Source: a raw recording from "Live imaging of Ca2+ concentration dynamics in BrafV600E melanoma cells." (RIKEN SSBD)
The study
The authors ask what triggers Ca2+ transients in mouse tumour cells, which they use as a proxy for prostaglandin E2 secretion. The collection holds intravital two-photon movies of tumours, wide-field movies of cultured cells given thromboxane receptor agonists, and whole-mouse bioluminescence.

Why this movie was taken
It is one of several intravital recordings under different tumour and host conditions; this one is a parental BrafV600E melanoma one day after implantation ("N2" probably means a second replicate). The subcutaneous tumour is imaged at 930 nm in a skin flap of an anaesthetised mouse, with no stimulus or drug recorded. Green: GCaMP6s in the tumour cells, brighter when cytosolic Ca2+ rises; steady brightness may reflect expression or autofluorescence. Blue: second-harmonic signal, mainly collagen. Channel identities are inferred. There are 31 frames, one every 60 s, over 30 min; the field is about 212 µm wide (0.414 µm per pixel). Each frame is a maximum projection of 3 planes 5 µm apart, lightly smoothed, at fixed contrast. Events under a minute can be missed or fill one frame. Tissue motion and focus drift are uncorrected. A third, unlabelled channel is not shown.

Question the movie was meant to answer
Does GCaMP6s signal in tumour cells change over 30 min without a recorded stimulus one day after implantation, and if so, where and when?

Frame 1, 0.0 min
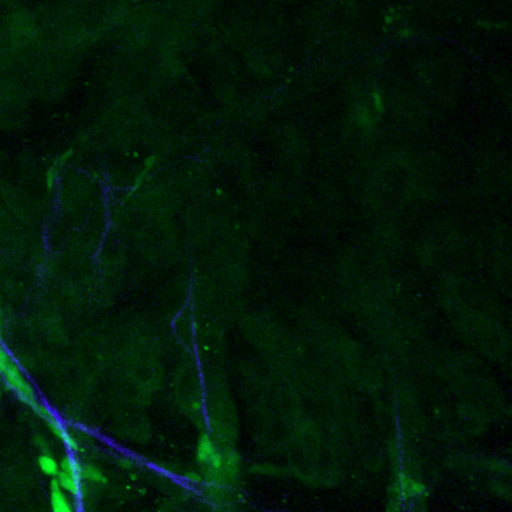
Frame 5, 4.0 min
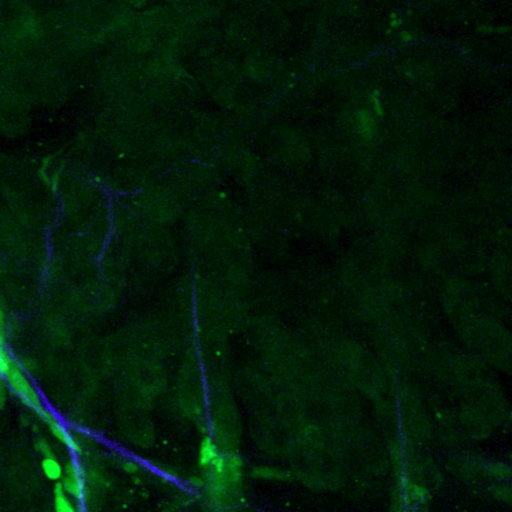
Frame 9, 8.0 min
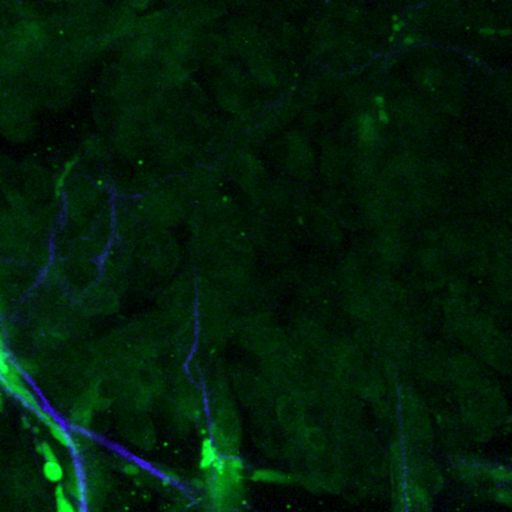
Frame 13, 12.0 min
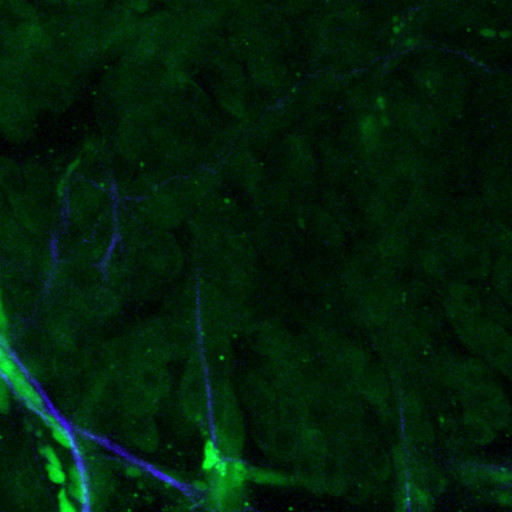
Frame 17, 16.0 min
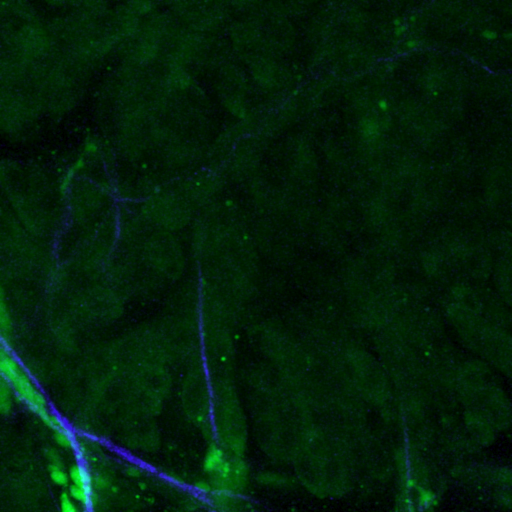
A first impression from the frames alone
Three neighbouring bodies light up within the same minute, including one across a gap. Seen: all three are near background at 0 min, bright in the 1 min frame and gone at 2 min, while the dim cells around them keep their pattern. Inference: gap-junction coupling could join the touching pair, but the separated tapered body points to a shared diffusible signal, an unseen thin process or out-of-plane contact. A multicellular event without recorded stimulation bears directly on what triggers these transients.

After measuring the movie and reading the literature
Neighbouring tumour cells flash in the same minute
In a day-old mouse melanoma, two touching tumour cells and a third body a few micrometres away showed a brief calcium flash in the same frame, once in 31 one-minute frames, but the third body flashed again without them 17 minutes later, and nothing here shows that a shared signal linked the three.

The decisive test, faster imaging plane by plane with a receptor or gap-junction block, cannot be run here, and the substitute, recurrence in other movies, came out mixed. So the event stands and its cause does not.

One day after implantation the calcium sensor shows few flashes in these tumour cells. In one frame of 31, a round cell, a touching spindle cell and a small tapered body rise about 15-, 11- and 11-fold and are dark a minute later. Tissue shift was about a pixel or less, and puncta and dim tissue kept their pattern, so sideways motion or a large depth jump is unlikely. A maximum projection of three planes cannot create the flash, but it can hide depth: touching cells may overlap, and the apparent gap may be bridged outside the planes. One frame a minute also hides order, so "together" means within one acquisition. In tumours filmed every 6 s, about 60% of strong events last under a minute, so a one-frame flash is expected.

A body at the tapered one's position flashes again at 18 min, covering 396 of 401 of its earlier pixels (55-93% if registration erred by 5 px), while the pair shows no flash. It is therefore probably a separate cell. Against this, the dim pattern around the pair had drifted by then (correlation 0.77, from about 0.9), so the pair could be partly out of focus. The second outline reaches 3-5 um from the pair, against 5-6 um before, so the gap is no argument for diffusion.

Coincidence is not excluded. A body flashing in 2 of 31 frames matches the pair's one frame 6.5% of the time, and this event was chosen for being striking; any two of four units share a frame in 18% of draws, but three of five independent firings in about 1%. N1 shows neighbouring bodies rising together, but those in its clearer group never fire apart, so may be one cell, and its clustering survives at one threshold only (p 0.011, then 0.23). N2 shows none. The NOG host has a weak excess inflated by fragments; the clodronate movie moves too much.

I conclude that a touching pair may well have fired as a unit, and that a neighbour fired in the same minute, linked or not. The nearest paper opened, the group's review, already reports such melanoma transients and names endothelial thromboxane A2 as the major ligand; another paper counts simultaneous adjacent transients as one. What is left is a single group event of unknown cause. The dataset's own paper was not found.

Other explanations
Percentages below are for why the tapered body fired with the pair.
1. Independent firing in the same minute, about 40%. For: its solo flash at frame 19 and another cell alone at frame 23; any two of four units share a frame in 18% of random draws; N2 shows no clustering. Against: 6.5% for this match; three of five independent firings share a frame in about 1% of draws.
2. Contact, thin process or gap-junction coupling, including out of plane, about 23%. For: touching pair; gap only 3-5 um in frame 19. Against: no bridge resolved.
3. Common diffusible or vessel-derived ligand, about 22%. For: the group's review names endothelial TXA2 acting through Gq as the major ligand in this melanoma. Against: no test here; the other dim cells stayed dark; it also fired without the pair.
4. Part of one of the pair cells, about 10%. For: in N1 neighbouring bodies can share their whole time course. Against: two nucleus-like dark centres in the pair; a flash at the same place at frame 19 without the pair, though depth drift weakens this.
5. Focus jump, about 5%. Against: frames 1-3 keep the same dim pattern and puncta. Single planes are needed to exclude it.

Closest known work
Nearest: PMC9903460 (passages opened). Same: mouse melanoma, GCaMP6s, intravital two-photon, spontaneous transients. Differs: passages read do not address synchrony. What is left as new is one instance of a pair plus a separate-looking body in one frame.
PMC10945702 (passages opened): PGE2 study in MDCK cells and mouse epidermis. Its Methods count two or more adjacent cells with simultaneous Ca2+ transients as one transient, so adjacent simultaneous firing was anticipated. Differs: tissue; the passages read do not analyse a separated body.
PMC5640625 (abstract only): astrocyte waves spread proximally by gap junctions and distally by ATP. Differs: cells, mechanical trigger.
PMC3997029 (abstract only): modelled astrocyte waves. Differs: system.
PMC4359305 (abstract only): intravital tumour Ca2+ under phototherapy. Differs: evoked, not spontaneous.

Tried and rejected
- Automatic event count in the main movie: most hits come from the bright, moving lower left and low-contrast patches, so only flashes checked by eye and ROI were used.
- First detection in the 6 s movies gave over 500 noise detections each and was dropped.
- First N1 clustering test (p 0.0005) was inflated by frames 1-3; after removing start and end events p is 0.011, and 0.23 at the higher threshold.
- N1 pairs at frames 104 and 116 look like pieces of one elongated cell. In the frame 42-58 group both bodies rise together, share a dip at frame 50 and reach the display ceiling, so a leader cannot be read. The lower body of the second N1 group has an irregular trace, spoiled by motion in a fixed window.
- Gap quoted at thresholds 9 and 12 only; at 6 the bodies merge.
- Pair's silence at frame 19 is weakened by likely depth drift.
- Second punctum jumped onto the lit cell in frame 2 and was unusable as a landmark.
- Clodronate movie excluded for motion.

